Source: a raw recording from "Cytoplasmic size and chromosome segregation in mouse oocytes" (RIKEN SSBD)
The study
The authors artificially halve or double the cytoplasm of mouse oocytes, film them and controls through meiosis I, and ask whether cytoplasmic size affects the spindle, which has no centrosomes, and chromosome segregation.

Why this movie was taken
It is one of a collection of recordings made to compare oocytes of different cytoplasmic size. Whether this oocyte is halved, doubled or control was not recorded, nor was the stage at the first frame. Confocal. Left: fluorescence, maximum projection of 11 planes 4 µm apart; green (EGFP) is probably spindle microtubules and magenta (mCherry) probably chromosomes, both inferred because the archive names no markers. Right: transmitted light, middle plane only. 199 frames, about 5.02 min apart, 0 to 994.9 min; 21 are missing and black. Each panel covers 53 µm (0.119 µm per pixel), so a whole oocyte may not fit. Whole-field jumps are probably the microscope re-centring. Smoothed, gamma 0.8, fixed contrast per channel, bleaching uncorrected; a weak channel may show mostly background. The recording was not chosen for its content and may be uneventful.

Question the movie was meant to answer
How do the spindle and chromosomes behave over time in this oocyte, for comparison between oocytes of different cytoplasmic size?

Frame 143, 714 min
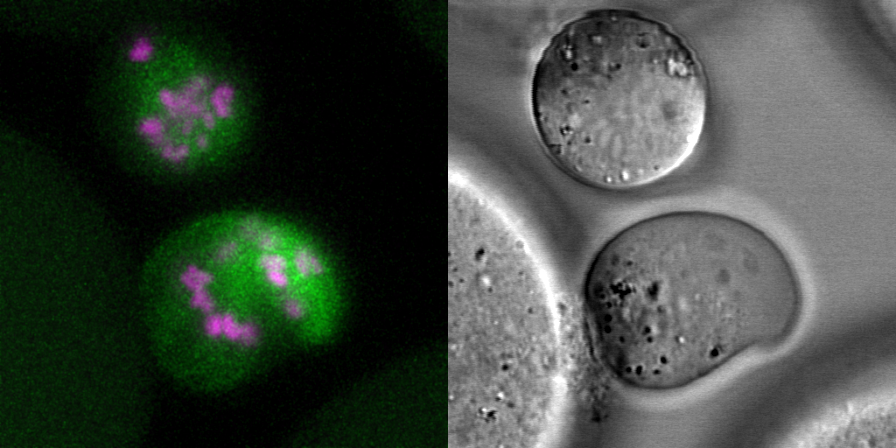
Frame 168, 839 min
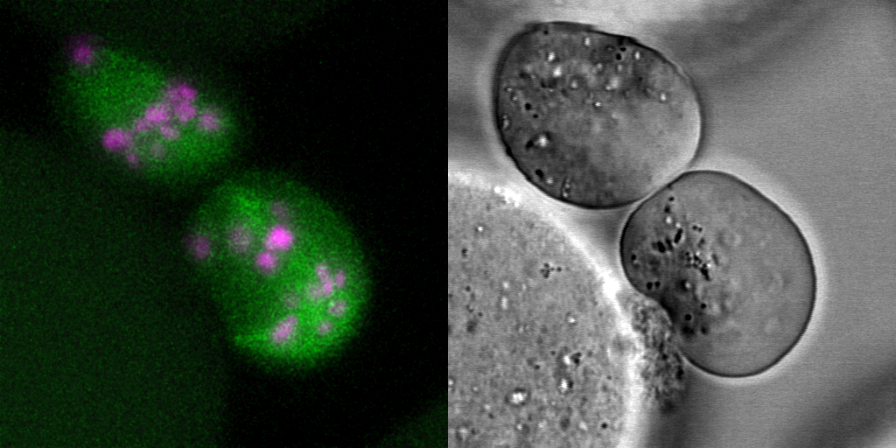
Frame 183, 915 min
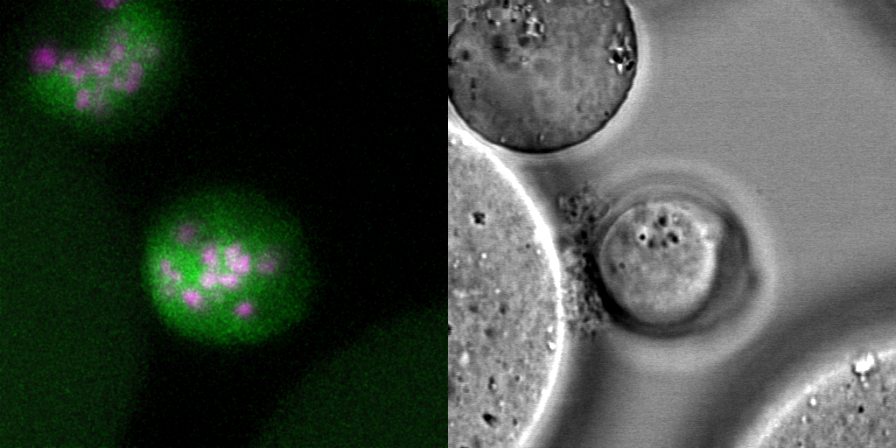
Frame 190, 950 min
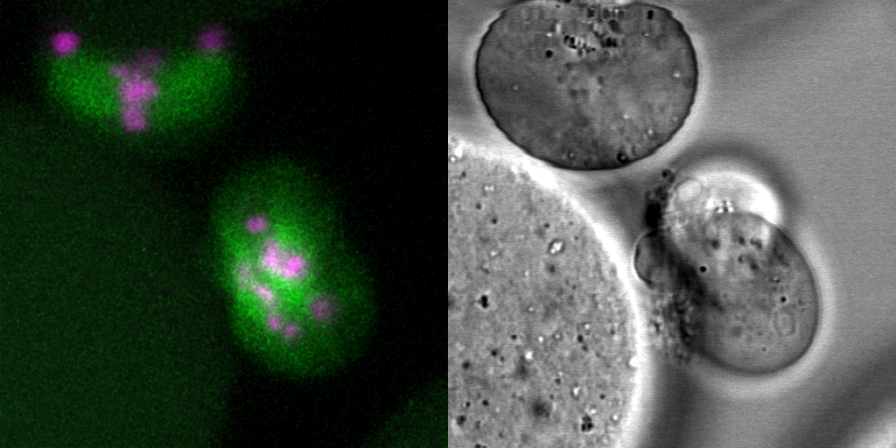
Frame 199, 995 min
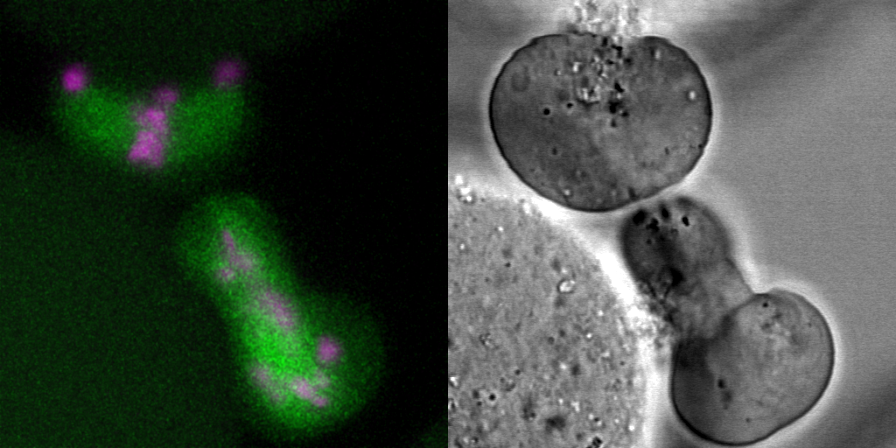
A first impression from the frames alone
The polar body constricts into a long neck with chromosomes strung through it. Frames show two lobes and a middle bulge at about 955-965 min, then a longer neck by 995 min with chromosomes and microtubules along its length. No plate or pair of clean chromosome sets precedes this. Established: cytokinesis normally follows anaphase and is placed by a midzone. Inference: contractility may have switched on without organised segregation, either as attempted cytokinesis or as early fragmentation. The three-lobed stage suggests more than one contractile zone, which would be unusual for a single midzone-placed ring.

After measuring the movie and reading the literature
A polar body pinches without clear chromosome separation
In one of the three late polar bodies that could be followed, about eight hours after it was cast off by a mouse egg, the small cell turned on end and back, came out as a two-lobed body with a bulge between the lobes, and kept narrowing while its chromosomes stretched into the neck; why it pinched was not tested.

What drives the pinching could not be tested: there is no membrane, myosin, cell-cycle or death marker and no 3D stack. Two shape tests also failed their controls. Half-maximum green width gave 6-7 um in convex cells as well, and neckless polar bodies matched this one in solidity or length. The neck is therefore mainly a visual finding, in 1 of 3 polar bodies with a late view.

The cell is the first polar body of the tracked oocyte, cut off around 500 min and followed to the end, with some black frames. Its chromosomes stay condensed and scattered, without a lasting plate. The neighbouring polar body has a plate and no neck.

The shape itself is clear in transmitted light. At 955 min there are two lobes with a bulge between; by 995 min there is a straight neck. The fitted cell lengthens from 26.7 to 32.9 um. The magenta span grows from 13.1 to 19.5 um, more than the outline lengthens, and forms a fused streak in the neck.

The timing needs correction. Between about 870 and 955 min the cell tips end-on and back: projected area falls from about 340 to 227 um2 and later recovers to 338. A smaller disc over a larger blurred one shows that a lobe probably formed by 895-935 min. The reader's refuting condition is thus half met. Projection exaggerates the change, but probably did not create it: side-on before tipping there was no such neck, and remodelling continued once area was stable. Residual depth tilt cannot be excluded.

Cytokinesis remains unproven. The final magenta divides about 48/52, 11.5 um apart, but groups 9.8-10.1 um apart existed at 628 and 819 min, and one final group lies in the neck. An anaphase hidden end-on is possible. Two notches bracket the bulge on the right and one indentation is seen on the left beside debris, so two rings are not shown. Blebbing fits the report that mouse first polar bodies degenerate soon. Outside force is possible, though earlier contact with the neighbour gave no neck.

It repeated in 0 of 3 movies, only one informative: there the polar body elongates to 34 um without a neck.

The record's abstract is silent on polar body fate; the paper could not be opened. The nearest opened result is one- or two-site deformation in haploid mouse blastomeres; worm oocytes form a ring without segregation. What is left as new is one truncated, unexplained polar body event. Longer 3D imaging with membrane, myosin and death markers would decide.

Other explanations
1. Pure rotation or projection (about 15%): FOR, area dip and recovery over 174-199, overlapping discs at 179-190, a concave left side already at 164-174, and non-specific shape numbers. AGAINST, no comparable neck side-on at 164-174, and bulge-to-neck remodelling continued after area settled at 332-339 from frame 193.
2. Cytokinesis after a disordered anaphase hidden end-on: FOR, magenta groups 4.9 um apart at 188 and 11.5 at 199, near 48/52, green continuous through the neck. AGAINST, similar groups existed 170-370 min earlier; one group sits in the neck; no plate or paired sets resolved; the end-on view compresses separation.
3. Fragmentation or blebbing: FOR, bulge that later smooths, unequal lobes, a small rounded outline beside the cell at 188-190 that may be a bleb or debris, earlier instability at 138-144. AGAINST, no shed fragment seen forming, no visible DNA fragmentation by 995 min; no death marker.
4. Squeezing or tethering: FOR, upper lobe touches or nears the neighbouring polar body from about 192, and the left indentation lies beside debris at the oocyte. AGAINST, contact with that neighbour at 157-168 gave no neck; not otherwise tested.

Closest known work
Nearest opened: PMC12800424 (passages): haploid mouse blastomeres failing cytokinesis show membrane deformation at one or two sites after anaphase with anillin accumulation. Same: abnormal spindle and one- or two-site deformation. Differs: mitotic embryo cells, after anaphase, marked ring. Left as new: only that a first polar body shows a similar shape once, cause unknown.
PMC7571700 (passages opened): C. elegans klp-18 oocytes form a polar body contractile ring without spindle bipolarity or chromosome segregation. Same: constriction without organised segregation. Differs: worm oocyte, ring marked.
PMC10569601 (passages opened): microtubules oppose membrane ingression in the worm oocyte. Mechanism lead only.
PMC3179692 (passage opened): midzone furrowing and cortical cap in mouse egg polar body extrusion; not a dividing polar body.
PMC9337984 (passage opened): states that mouse PB1 degenerates soon after extrusion; fits rival 3.
That first polar bodies can divide or fragment is background from memory; no opened paper shows it.

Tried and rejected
Onset at frame 191: rejected, a lobe is seen in overlap earlier. Half-maximum neck width: failed its control, since convex cells give the same value. Solidity or elongation as a neck test: rejected, neckless polar bodies match one or the other. Automatic neck/lobe ratio: weak, the cut did not always track the notch. Two-group magenta split as evidence of anaphase: rejected, similar at 126 and 164. Chromosome counting: rejected, 9-15 maxima merge and split in projection. Two contractile rings: not resolvable in one transmitted plane.

